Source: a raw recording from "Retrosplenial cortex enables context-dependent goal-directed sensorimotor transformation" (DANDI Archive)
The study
Thirsty head-fixed mice learn to lick for water after a brief whisker deflection, but only while one of two background noises plays; licking after a tone is always rewarded. The authors ask how context changes the flow of cortical activity from sensation to movement.

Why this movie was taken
One of many sessions in which a blue laser is aimed at one cortical site per trial, to excite inhibitory neurons (VGAT-ChR2, inferred). Widefield jRGECO1a dF/F of left dorsal cortex through the skull; brighter means more population calcium, but blood volume also matters and is uncorrected. Light under the laser can brighten jRGECO1a artefactually. Single cells are not resolved. Anterior right, lateral up, midline at bottom; top right corner is outside the brain. 27.8 µm pixels before 2x enlargement; 0.1 s per frame (5 raw frames averaged). Four 5 s trials are joined, so the picture jumps at 5, 10 and 15 s. Brown noise, whisker not rewarded; no lick responses. No-stimulus trials at 1 and 6 s, laser 1-2 and 6-7 s at the control site off the left edge. Whisker deflections at 11 and 16 s, laser 11-12 s at x 49%, y 31% and 16-17 s at x 27%, y 17%. Approximate atlas positions (x, y %): whisker S1 (36,42), S2 (34,26), whisker motor (70,81), retrosplenial (43,90).

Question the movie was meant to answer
Does cortical brightness change around the whisker deflections and laser periods, where and when, and how do the trials differ?

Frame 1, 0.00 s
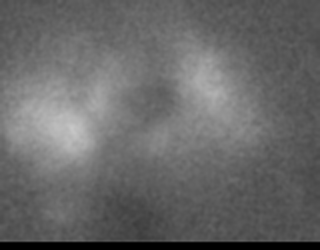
This is the left dorsal cortex of an awake, head-fixed mouse. jRGECO1a reports calcium entering active neurons, summed over thousands of cell bodies and their neuropil, with blood volume mixed in. In mice generally, a whisker deflection travels through brainstem and thalamus to whisker S1, then within tens of milliseconds to S2 and whisker motor cortex; frontal circuits can then help turn sensation into licking. Here brown noise signals that the whisker is unrewarded, so the question is how far that signal spreads. The laser should drive VGAT-ChR2 inhibitory neurons, whose GABA release silences nearby pyramidal cells, first aiming at a control site outside the imaged area and later at lateral cortex with whisker deflections.

No stimulus or laser has yet arrived, but the cortex is not quiet or uniform. Population signal is highest in a posterior territory behind whisker S1, probably visual or parietal association cortex, and in an anterolateral patch, probably orofacial sensorimotor cortex. Between them lies a weaker area just anterior to whisker S1, and the retrosplenial midline is lowest. Such patterned spontaneous activity commonly accompanies small movements and arousal changes in awake mice, though no behaviour is shown here, and slow haemodynamics could contribute. Any evoked response must be judged against this shifting baseline.

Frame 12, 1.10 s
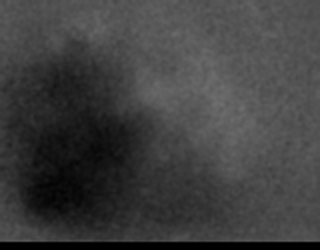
Posterior cortex swings from its strongest signal to a deep trough, probably because many neurons stop firing together. The anterolateral activity fades first, within about 0.4 s, and returns briefly at 0.5 s, while the territory behind whisker S1 stays high. Posteromedial cortex then dips at 0.6 s and recovers within 0.1 s. A weaker medial dip is present at 0.9 s, and by 1.1 s the trough covers posterior and medial cortex, including part of whisker S1, sparing anterolateral cortex. These swings are too fast for blood volume alone, so I now give haemodynamics less weight than before. They resemble the synchronised low-frequency fluctuations known from quietly awake mice.

The deepest trough follows the start of the control laser at 1.0 s, and the light probably helped cause it. Posterior cortex also dimmed in all seven control-laser trials of three other recordings, usually within 0.1-0.2 s, but not in a calcium-insensitive control mouse, and the direct optical artefact would brighten jRGECO1a instead. Stray light may excite nearby VGAT-ChR2 neurons, or the mouse may react to seeing the flash. The briefer dips before the laser show that ongoing activity alone can do something similar, so it may add here.

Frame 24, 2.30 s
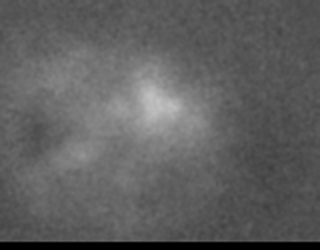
Posterior cortex is suppressed rhythmically during the laser period, then its neurons become active together again. Signal behind and partly over whisker S1 falls at 1.1, 1.3, 1.5 and 1.7 s and partly recovers in between, a flicker near 5 Hz, the fastest this frame rate can show. The trough is deepest at 2.0 s, shrinks to a posterior remnant by 2.1 s, and gives way to raised signal by 2.3 s. In other awake mice, bouts near 5 Hz occur in visual and retrosplenial cortex, spontaneously or after a visual stimulus (PMC12894671). Under the same control laser, other recordings also show lowered, often flickering posterior signal that recovers at offset, so the laser link is likely. Spillover from the posterior control site may excite VGAT-ChR2 neurons, whose GABA silences pyramidal cells, or the visual system may respond to the light; this movie cannot tell which.

The 2.3 s signal could be rebound, as seen after optogenetic silencing elsewhere, but it peaks just anterior to whisker S1, largely outside the trough, so ongoing or movement-related activity may contribute. Anterolateral cortex also brightens separately around 1.5 s, then fades, perhaps with an orofacial movement. The 6-7 s repeat will test the laser link.

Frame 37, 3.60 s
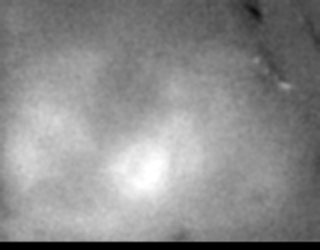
Cortex anterior to whisker S1 falls nearly silent, and then most of the imaged cortex becomes active together. At 2.5 s posterior neurons are strongly active while frontal-medial cortex has dipped. By 2.7 s the trough has spread around a weaker-dipping centre, fills it by 2.8 s, and by 3.0 s is deepest where the 2.3 s activity had peaked. It fades by 3.4 s. With the laser off since 2.0 s and no whisker deflection, this deep trough probably reflects synchronised ongoing activity. It lies in frontal and sensorimotor cortex, not in the posterior territory that dimmed under the light, so it need not share that cause.

Between 3.4 and 3.6 s, calcium signal surges, strongest medial to whisker S1, probably in trunk or hindlimb sensory cortex, with a second posterior peak. Haemodynamics are too slow to explain this jump. Sharp paired dark and bright features appear along the anterolateral edge, suggesting that the brain shifted, so the mouse probably moved. Body movement and arousal broadly activate cortex in other mice, although displacement may add some false signal near edges and vessels.

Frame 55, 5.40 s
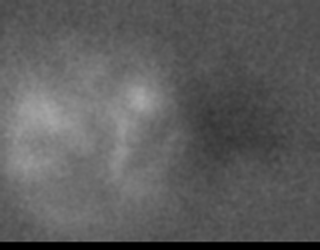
Somatosensory cortex stays strongly active after the surge, then quietens from front to back. The patch medial to whisker S1 persists to 4.2 s. A compact focus appears anterior to whisker S1 at 3.7 s, probably in forelimb or orofacial cortex, is strong through 3.9 s and fades by 4.2 s. This sequence would fit sensory feedback and motor-related input during movement. The edge displacement features have gone by 4.2 s while the medial signal remains, so that signal is probably largely calcium. The patch rallies briefly at 4.6 s; by 4.8 s it has mostly faded, leaving posterior activity around a weaker centre, possibly visual areas.

The renewed activity at 5.0-5.1 s belongs to a new trial, so it is not a rebound. The medial patch, now extending toward probable forelimb cortex, collapses by 5.4 s. A small focus just anterior to whisker S1 and a moderate posterior signal remain, while frontal cortex lateral to whisker motor cortex forms a shallow trough. Neither laser nor whisker deflection is present, so ongoing activity or movement is the likely source. The 6 s laser therefore meets an already changing cortex.

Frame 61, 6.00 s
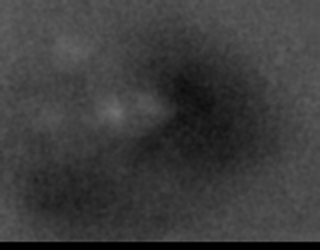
Frontal cortex falls into a deep, synchronised quiet state before the laser starts, so light cannot have caused it. Until 5.6 s, brief activity flickers through sensorimotor cortex: a focus anteromedial to whisker S1 appears at 5.5 s and is gone 0.1 s later, when signal is high just anterior to whisker S1 and in whisker S1 itself. These short, local bouts may be forelimb or orofacial input. Signal then drops ahead of whisker S1 from 5.7 s and deepens sharply by 5.9 s, spreading toward whisker motor cortex. As at 2.7-3.0 s, many neurons probably stop firing together, perhaps through withdrawn excitation and recurrent inhibition.

At 6.0 s, when the laser begins, posterior activity collapses and a separate posteromedial trough appears, while whisker S1 keeps a small active focus. Posterior signal had been fading slowly since 5.6 s, but about 2% dF/F is lost in this single 0.1 s step. The match with the 1.0 s laser onset makes light a likely contributor, through spillover onto VGAT-ChR2 neurons or the mouse seeing the flash. A shallower posteromedial dip at 5.6 s shows that ongoing activity can add.

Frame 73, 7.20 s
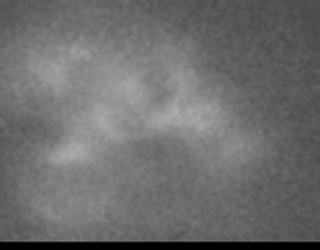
Posterior cortex is again suppressed in pulses under the control laser, while a frontal quiet state that began earlier recovers. By 6.1 s posterior and posteromedial signal has fallen to one of its lowest levels; it returns almost to baseline at 6.2 s, falls again at 6.3 and 6.5 s, and is deepest just behind whisker S1 at 6.8 s. Whisker S1 and cortex just anterior to it form a compact active island at 6.2 s that collapses by 6.4 s. Frontal cortex has recovered by 6.6 s, so the remaining trough lies behind and medial to S1, as in the travelling up-and-down waves known from quiet mice.

On average, posterior cortex is held down as strongly as at 1.1-1.9 s, with the same flicker near 5 Hz, so this repeat supports the laser link. Spillover onto VGAT-ChR2 neurons or a visual reaction to the light could both produce it; the frontal part, which began before the light, is probably ongoing activity. Activity fills sensorimotor cortex by 7.0 s and nearly all posterior cortex by 7.2 s. Posterior recovery just after offset fits release or rebound, but frontal recovery began during the laser, so an ongoing wave or movement probably adds.

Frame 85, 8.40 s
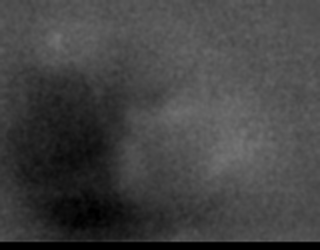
Cortical activity splits into a posterior and an anterolateral population, then posterior cortex drops into two brief quiet states. By 7.4 s calcium signal concentrates posteromedial to whisker S1 and in cortex ahead of it, probably forelimb or orofacial sensorimotor cortex. The anterior population peaks at 7.8 s as the posterior one weakens, so they are not simply rising and falling together. Movement could drive this anterior bout, although no behaviour is shown.

Both have weakened by 8.0 s. By 8.2 s posterior signal has collapsed, most deeply in posteromedial cortex; it recovers to near baseline at 8.3 s, and at 8.4 s a second trough is wider, reaching laterally and forward to whisker S1, while frontal cortex stays moderately active. Two troughs 0.2 s apart fit a short bout of the 5 Hz rhythm known from mouse visual and retrosplenial cortex (PMC12894671). With no whisker deflection and the laser off for over a second, direct light-driven inhibition is unlikely. The network can therefore generate this flicker without light, which the control laser may trigger or amplify.

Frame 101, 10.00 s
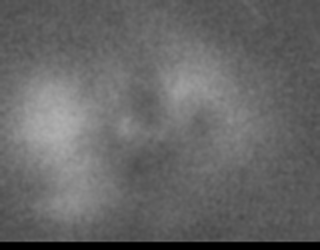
Without any stimulus, quiet and active states keep alternating between posterior and anterior cortex. Posterior signal recovers by 8.6 s, then at 8.7 s a new trough covers it and whisker S1, sparing a small lateral island near S2 and a band anteromedial to S1, probably limb cortex. By 8.8-8.9 s posterior and retrosplenial cortex have recovered while the trough lies anterior to S1. By 9.2 s signal has collapsed across posterior, medial and frontal cortex, deeper than before, yet it rebounds across all of them by 9.3 s. A focus in probable trunk or hindlimb cortex appears at 9.5 s, and by 9.7 s the trough is again ahead of S1. These swings, each lasting one to a few tenths of a second, support synchronised rhythms, probably with thalamocortical involvement, rather than lingering laser inhibition.

At 10.0 s a new trial begins, so its higher signal is not recovery from that trough. Posterior and anterolateral cortex are active, with a tiny focus beside whisker S1. The 11 s laser will aim next to this anterolateral population, so its state just beforehand matters.

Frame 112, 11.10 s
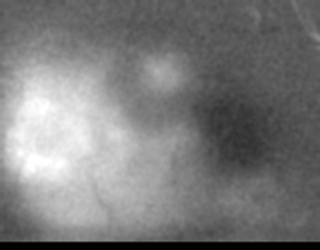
A broad wave of activity, probably linked to movement, is already sweeping the cortex when the whisker and laser stimuli arrive, so they cannot have started it. Posterior activity collapses by 10.6 s, leaving a focus in whisker S1 that spreads forward by 10.7 s. By 10.9 s calcium signal surges across sensorimotor and posterior cortex, with faint displacement-like edge features resembling those at 3.6 s.

Posterior cortex is nearly at its peak by 11.0 s and scarcely higher at 11.1 s, strongest in a ring behind whisker S1, in probable visual cortex. This is therefore mostly the continuing wave rather than a response to seeing the laser, and it is not a clean whisker response, which should centre on S1. The small round signal at the laser site is probably optical artefact. Around it, and just anterior to S1, the earlier activity has dropped, as VGAT-ChR2 silencing predicts. The deepest trough lies about 1.6 mm away in frontal cortex, where signal was already falling at 11.0 s. Silencing can spread 1 mm or more as excitation is withdrawn (PMC6892606), so lost excitatory drive or an ongoing down-state is likelier there than direct inhibition.

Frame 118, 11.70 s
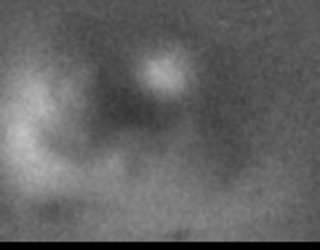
Limb sensorimotor cortex joins the wave, but activity stops abruptly at the cortex around the laser target. Signal medial to that site, probably in forelimb or hindlimb cortex, peaks at 11.3-11.4 s, drops by about a third at 11.5 s and is mostly gone by 11.7 s. Edge displacement features fade over the same period, so a brief body movement with sensory feedback is a likely source.

The sharp lateral border of this activity curves around the laser spot, fitting GABA release from VGAT-ChR2 neurons that keeps nearby pyramidal cells from joining in. The spot rises and falls with the surrounding tissue, but its excess over that tissue stays nearly constant from 11.2 s, supporting optical artefact. Frontal cortex largely recovers by 11.3 s with the laser still on, which argues against direct inhibition there.

No discrete whisker S1 response stands out; a small focus just medial to it at 11.2-11.3 s could be whisker-related but is swamped by the wave. By 11.7 s whisker S1 lies in a moderate trough, from spreading inhibition or a post-wave down-state, and strong activity survives only in far posterior cortex.

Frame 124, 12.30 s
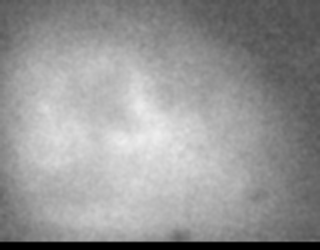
Sensorimotor cortex is released from silence as the laser ends, then joins a much broader burst of activity. Up to 12.0 s, a moderate trough holds about level just medial to whisker S1 and toward frontal cortex lateral to whisker motor cortex, while posterior activity expands up to its edge. This trough lifts by 12.1 s, just after laser offset, which fits GABA release from VGAT-ChR2 neurons stopping and pyramidal cells resuming firing. The frontal part recovers too, perhaps because excitation from S1 returns, although it had also recovered once with the laser on. The laser spot fades by 12.2 s, as expected of optical artefact.

By 12.3 s nearly all imaged cortex is active, strongest just anteromedial to whisker S1, probably in limb cortex, with anterolateral cortex weaker. Rebound may contribute near the target, but posterior and medial areas that were not silenced surge as well, so movement or arousal probably adds. At 1.3 s after the deflection, this is not a direct whisker response. Activity also rose after the two control laser periods, so a general reaction to light offset remains possible.

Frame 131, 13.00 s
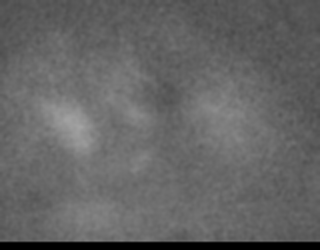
Limb sensorimotor cortex drives the burst to its peak, then most of the imaged cortex quietens from front to back. Signal is highest at 12.4 s in a band from medial to whisker S1 forward, probably hindlimb and forelimb cortex, while frontal and posterior areas are also active. Because this peak lies medial to the laser target, and a similar limb region peaked at 11.3-11.4 s with the laser on, movement-related input now seems likelier than local rebound from inhibition.

The limb signal fades through 12.6 s and has more than halved by 12.8 s, outlasted by posterior cortex, possibly visual areas, which forms a ring around a weaker centre at 12.9 s. Falling calcium and indicator unbinding probably lag the end of firing. Only a narrow posterior band stays clearly active at 13.0 s, with weak frontal activity.

A small trough then appears beside the former laser target, a second after laser offset. Since this cortex can quieten without light, the 11.7-12.0 s silence was not necessarily all laser-driven.

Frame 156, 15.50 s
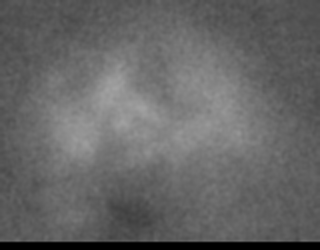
Posterior cortex falls silent and recovers several times with no stimulus, then a new trial begins with sensorimotor cortex already active. A deep posterior trough appears at 13.3 s, while a compact focus is bright anterior to whisker S1, probably in limb or orofacial cortex. It lifts within 0.1 s, and further troughs follow at 13.6 s, 13.8 s and, deepest, 14.1 s, sparing anterior sensorimotor cortex; at 13.7 s the same area is briefly well active. By 14.7 s these posterior neurons are strongly active, with a band reaching through whisker S1 as frontal cortex dims. Probably many cells stop firing together and then recover through recurrent or thalamocortical excitation. Since the laser went off at 12 s, neither such fast posterior pulses nor a strong surge after silence requires light, even if light can favour them.

The weak area at the former laser target persists at 13.8 s and, faintly, in the new trial; a similar area preceded any light, so it is probably partly intrinsic.

At 15.5 s whisker S1 and anterolateral cortex are moderately active while retrosplenial cortex dips, so the 16 s deflection will again meet an uneven baseline.

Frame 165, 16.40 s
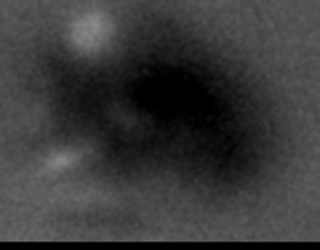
Sensorimotor cortex sinks into one of the deepest, widest quiet states in the movie as the second whisker-laser trial begins, but the state started before the light. A trough ahead of whisker S1 is visible by 15.7-15.8 s and deeper by 16.0 s, when frontal cortex also dips, so ongoing network withdrawal probably seeded it. Posterior cortex dips for one frame at 15.6 s. Cortex between the laser site and S1 then falls by 16.1-16.2 s, consistent with VGAT-ChR2 neurons releasing GABA. The deepest point lies about 1.4 mm away, so lost excitation is likelier there than direct inhibition.

An S1 focus at 16.0 s stands out from its surroundings more than at any other moment. It matches in place and strength the response to a deflection in another recording of this mouse, so a brief whisker response is plausible. A weaker focus preceded it and the laser spot appears only at 16.1 s, so ongoing activity cannot be excluded. It is nearly gone by 16.2 s, with no clear forward spread to whisker motor cortex.

A compact posterior focus appears at 16.1 s, peaks at 16.2 s and is still visible at 16.4 s, beside the probable artefact at the laser. It is probably visual cortex responding to the laser flash, although the control trials showed no such clear focus.

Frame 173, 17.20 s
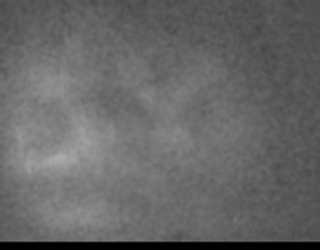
Sensorimotor cortex stays silenced for the rest of the laser period, then most of the imaged cortex becomes active soon after it ends. At 16.5-16.6 s the quiet state spreads over whisker S1 and posterior cortex. Posterior cortex recovers for one frame at 16.7 s and falls again by 16.8-16.9 s, much as it pulsed under the control laser, while frontal cortex recovers with the light still on. Sustained GABA release from VGAT-ChR2 neurons may hold lateral cortex down, whereas a visual or network reaction to the light may explain the posterior pulses. Signal reaches the display floor over S1 and ahead of it, so the exact core of the trough cannot be followed.

The laser artefact and most of the trough have gone by 17.1 s, fitting release from inhibition. By 17.2 s activity is strongest posteriorly, including at the 16.2 s focus, probably visual cortex. Rebound, light offset or arousal could each contribute; broad activity has now followed all four laser periods, controls included, so it is not specific to silencing the lateral targets. No late whisker response stands out.

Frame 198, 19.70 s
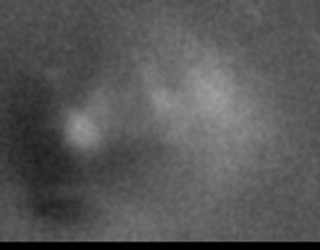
Sensorimotor cortex joins the burst after the laser, then the cortex returns to alternating quiet and active states. By 17.6 s posterior activity is joined by a sharp curved band ahead of whisker S1, probably in forelimb or orofacial cortex, and by small frontal foci. The foci fade by 18.0 s, while the band persists and a spot lights up medial to S1, probably in limb cortex. The band then condenses into a strong focus just anteromedial to S1 at 18.1-18.2 s. Movement-related input is plausible; at 1.6 s or more after the deflection, a direct whisker response is not.

Posterior cortex rallies by 18.7-19.1 s, dips by 19.4 s, recovers at 19.5-19.6 s and dips again at 19.7 s, as anterolateral cortex strengthens. With the laser off for over 2 s, network withdrawal is likelier than lingering GABA. Slight dimming near the former target at 18.2-19.3 s could be intrinsic or haemodynamic.

At 19.7 s a compact population posteromedial to whisker S1, perhaps in parietal cortex, is active beside the trough. Because such foci form without a stimulus, the 16.2 s focus was not necessarily a response to the laser flash.

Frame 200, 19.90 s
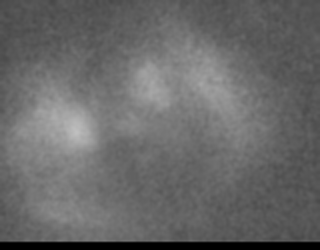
Posterior cortex switches from deep silence to strong activity within about 0.1 s, with the laser off for almost 3 s. The population posteromedial to whisker S1 was already active at 19.7 s. It strengthens at 19.8 s as the trough around it vanishes, and by 19.9 s forms the front edge of a broad posterior active zone. It may have helped restart its neighbours through recurrent excitation, but shared thalamic input would look the same at this frame rate.

Just anterior to whisker S1, signal dips at 19.8 s and a compact focus appears at 19.9 s, almost exactly at the 11-12 s laser target. Its neurons can therefore be strongly active again, so no lasting silencing is evident there.

Across the four trials, ongoing and probably movement-related swings are large, but two patterns track the light: posterior suppression during both control periods, also found in other recordings, and quiet cortex near the lateral targets that lifts at offset. A brief S1 focus at 16.0 s may be a whisker response; no clear spread to motor cortex emerged. One trial per whisker-laser condition cannot separate context, laser and spontaneous activity.

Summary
Cortical excitation and inhibition kept large neuronal populations alternating between shared activity and quiet. Posterior cortex often did so in pulses near 5 Hz, falling and recovering within 0.1-0.2 s, during both control laser periods (1.1-1.7 and 6.1-6.5 s) and briefly without light (8.2-8.4, 13.3-14.1 s). Similar bouts are known from mouse visual and retrosplenial cortex, arising spontaneously or after visual stimuli (PMC12894671). Surges at 3.4-3.6 and from 10.9 s came with signs of brain displacement, so movement and arousal probably drove them. Many changes took about 0.1 s, too fast for blood volume alone, although it may contribute to slower ones.

In the whisker trials, VGAT-ChR2 neurons probably released GABA that locally restrained pyramidal cells. Sensorimotor cortex around the targets stayed quiet through much of 11.1-12.0 and 16.1-17.0 s, recovering by 12.1 and 17.1 s. Ongoing quiet states contributed, since the second trough began before the light. By 19.9 s neurons near the first target were active again.

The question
Partly. Brightness changed around every event. The most reproducible laser-linked change is posterior: in both control periods mean signal behind whisker S1 fell by about 4.5% dF/F, flickered, and recovered after offset. It also fell in seven of seven control-laser trials in other recordings, but not in a calcium-insensitive control mouse. Light spilling onto inhibitory neurons or the mouse seeing the flash could cause it. Quiet cortex also bordered the 11.1-12.0 s target and lifted at offset; 16.1-17.1 s was similar but less specific. The target spots are probably artefact. At 11.1 s an ongoing wave masked any whisker response. At 16.0 s a brief S1 focus, the sharpest in the movie, matched the response to a deflection in another recording of this mouse, but had a weaker precursor; no clear spread to S2 or whisker motor cortex followed. Broad activity followed all four laser periods. With one trial per whisker-laser condition and no rewarded-context comparison, context effects cannot be judged.

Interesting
1. The control laser, meant to leave cortex untouched, was followed by pulsed suppression of posterior cortex near 5 Hz. A visible flash may trigger the visual-retrosplenial rhythm, or stray light may recruit inhibition. The suppression is clear and repeated; its cause and exact frequency are not, since 5 Hz is the fastest this frame rate can show. Test with masking light, mice without ChR2 but with a calcium indicator, and the full frame rate.

2. Posterior activity formed a ring around a weaker centre at 4.7, 11.0-11.1 and 12.9 s. Higher visual areas may be more active than the primary visual cortex they surround, perhaps with arousal. I am moderately sure of the pattern but unsure of the areas; vessels or dF/F normalisation could contribute. Test with retinotopic mapping and haemodynamic correction.

3. Frontal cortex lateral to whisker motor cortex fell quiet at 5.4 s without light and again at 11.1 s, about 1.6 mm from the laser. Silencing can spread 1 mm or more through lost excitation (PMC6892606), yet this area also enters down-states by itself, so remote troughs need not mean spreading inhibition. The overlap is fairly clear, the mechanism a guess. Test with frontal electrodes and laser pulses triggered at different phases of ongoing activity.

